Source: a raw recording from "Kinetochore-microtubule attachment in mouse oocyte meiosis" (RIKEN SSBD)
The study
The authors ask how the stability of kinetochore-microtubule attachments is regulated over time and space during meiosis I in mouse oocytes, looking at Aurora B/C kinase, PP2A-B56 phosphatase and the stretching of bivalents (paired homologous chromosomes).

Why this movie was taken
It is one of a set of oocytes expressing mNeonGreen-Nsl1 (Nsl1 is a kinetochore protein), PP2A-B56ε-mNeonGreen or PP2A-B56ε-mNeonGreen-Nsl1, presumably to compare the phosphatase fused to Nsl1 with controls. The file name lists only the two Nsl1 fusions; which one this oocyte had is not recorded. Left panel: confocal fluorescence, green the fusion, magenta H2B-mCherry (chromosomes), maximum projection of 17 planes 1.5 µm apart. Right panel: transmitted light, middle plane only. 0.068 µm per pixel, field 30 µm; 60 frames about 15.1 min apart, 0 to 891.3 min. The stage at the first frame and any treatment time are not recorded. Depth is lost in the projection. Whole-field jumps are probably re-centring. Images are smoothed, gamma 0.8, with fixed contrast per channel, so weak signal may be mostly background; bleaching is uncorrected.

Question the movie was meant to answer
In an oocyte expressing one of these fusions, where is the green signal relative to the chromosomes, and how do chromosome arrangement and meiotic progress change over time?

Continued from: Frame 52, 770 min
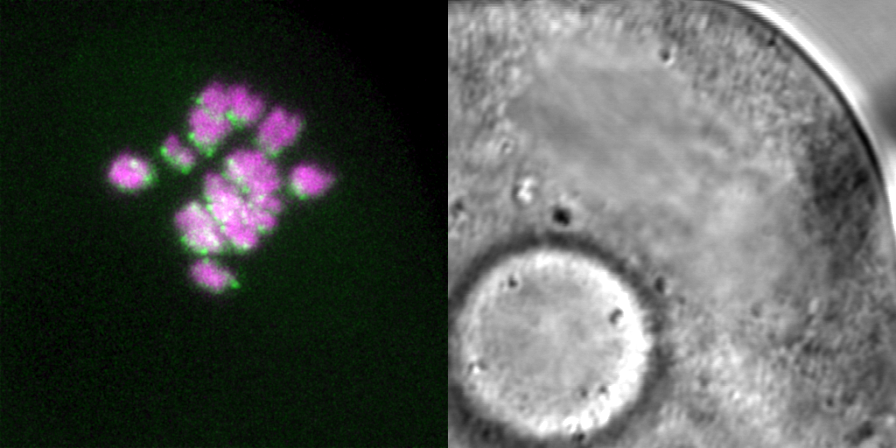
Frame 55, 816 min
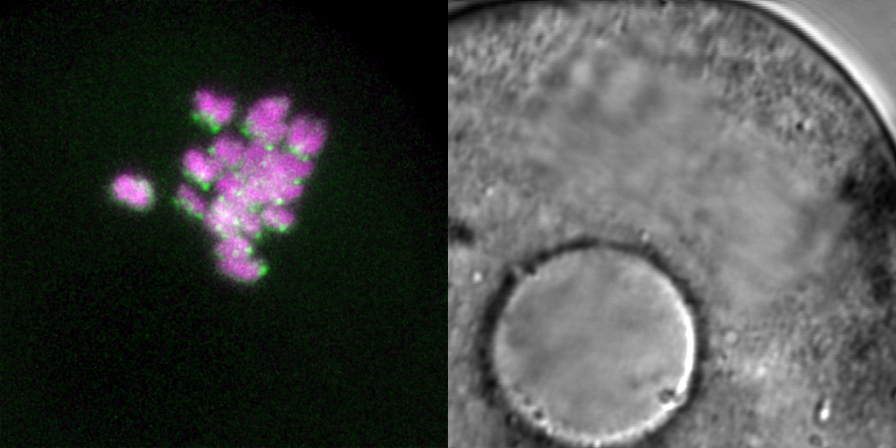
The meiosis II chromosomes have merged back into one group, but the oocyte still has not formed a plate. The outer tier broke into a chain by 786 min, and several bodies then joined the core, closing the gap by 801 min. This reversal shows the two-tier arrangement at 770 min was transient and strengthens failed alignment over anaphase II. Microtubules are probably still moving dyads, without holding them in balance.

The main group is now a wedge about 13 by 10 µm. One outer dyad keeps the fusion's foci on its group-facing side, whereas the small body keeps foci at both ends yet stays at the margin, so two-sided foci alone do not ensure alignment here. The farthest dyad moved outward, from about 3.5 to 5.5 µm from its neighbour, then partly returned to 4 µm, with foci mostly facing the group; it is probably not bioriented.

The spindle zone stays striated and its orientation persists. The round inclusion beside it has not clearly grown, as expected of an inert droplet; its changed texture probably reflects focus.

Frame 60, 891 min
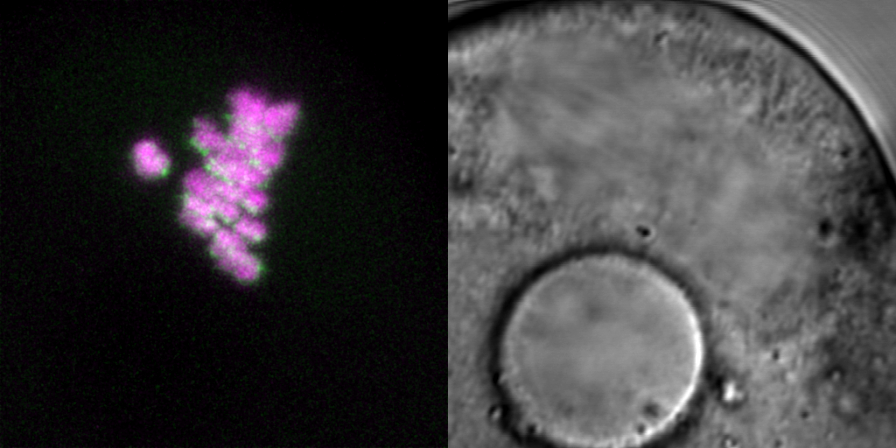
The oocyte has re-formed a rough meiosis II plate, so its spindle can still congress most dyads even after the plate was lost around 650 min. Outer dyads, including the small marginal body, joined the group between 831 and 861 min. By 876 min the former wedge was a compact plate, still about 13 µm long but only about 6 µm thick. I would therefore now call the earlier failure slow, unstable alignment rather than permanent failure.

The plate dyads again form roughly parallel bars along the spindle striations, many with the fusion's foci on both poleward sides, which suggests renewed biorientation. By 891 min the plate has staggered slightly and one dyad protrudes on the stray's side.

The stray dyad moved outward until about 861 min, then returned to about 4 µm from its neighbour. Its foci mostly face the plate, so it is probably still not bioriented. The dyads show no anaphase II by the end.

The fusion stays at kinetochores but now also coats the chromosome bodies, about three times as strongly as at 483 min and about twice as strongly relative to H2B-mCherry. Phosphatase bound along chromosomes is one guess. Without the fusion's identity or a matched control, the instability cannot be assigned to it.

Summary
In the mouse oocyte, kinetochores link chromosomes to an acentrosomal spindle; microtubules pull on these links, and kinases and phosphatases tune their stability. This oocyte begins with an intact germinal vesicle (0 min), which breaks down by 15 min. Compact bivalents resolve by 60 min and form a ring by 166 min, some stretched between kinetochores at both ends. Bivalents then occupy the ring's centre and adopt a shared axis by about 257 min, but I saw no tight plate. Homologues separate between 302 and 317 min, and a midbody forms at the cortex by 332 to 347 min with chromatin beyond it, supporting polar body extrusion. The retained set gathers into one mass (363 min), then disperses as dyads by 408 min without rebuilding a nucleus. Most dyads align by 468 to 483 min. The plate loosens, is lost by about 650 min, splits into transient tiers and re-forms roughly by 876 min. One dyad remains apart at 891 min, with no anaphase II.

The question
The movie answers this partly. At 0 min the fusion is largely kept out of the nucleus, apart from faint, probable centromeric foci; at 15 min it briefly coats all the chromatin. It then sits at kinetochores: bivalent foci about double in brightness from 60 to 151 min and drop by about half as homologues part, then partly recover on dyads from 408 min. It marks the probable midzone at 317 min and the midbody from 332 min, and during meiosis II it spreads along the chromosome bodies, about threefold from 483 to 891 min. Chromosomes pass from ring to loose shared-axis alignment, segregate by 317 min and enter meiosis II, where alignment is unstable. Microtubules, attachment type and phosphatase activity are not shown, projection blurs orientation, and without the fusion's identity or a matched control, neither timing nor instability can be assigned to PP2A-B56.

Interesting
1. The fusion moves strongly to the midzone and midbody, then onto chromosome bodies. A plain Nsl1 fusion would not be expected there, whereas PP2A-B56 can be redirected to KIF4A at the central spindle in anaphase [PMC12357305]. Among three other oocytes of the set, two with weak kinetochore foci also have an intense midbody, while one with strong foci shows no obvious midbody and little chromosome-body signal. Midbody signal therefore does not simply follow kinetochore signal, which hints at a phosphatase-carrying fusion here. Moderate confidence: the third oocyte divided partly along the line of sight, and expression levels are unknown. Test by imaging all three fusions at matched expression, including a B56-binding mutant.

2. Anaphase I comes about five hours after envelope breakdown, without a tight plate. The three other oocytes took about 5.7 to 6.7 hours and also had fairly loose groups, so this one is the earliest but only modestly so. Over-stabilised attachments might have silenced the checkpoint early. The timing is clear, the cause a low-confidence guess. Test with tubulin and Mad2 markers, cold-stable microtubule assays, and a catalytically inactive phosphatase fusion.

3. The meiosis II plate collapses and recovers, while a dyad stays apart with foci mostly facing the group. Attachments may be poorly corrected, or cohesion or spindle health impaired. The instability is clear, the cause unknown. One other midbody-positive oocyte also keeps a ragged meiosis II group, whereas the strong-foci oocyte holds a narrow plate. The large round inclusion is probably an injection oil droplet, present from 0 min and resembling inclusions in the other oocytes, so it is not evidence of stress. Test with labelled tubulin, chromosome spreads for cohesion, reduced illumination and uninjected controls.

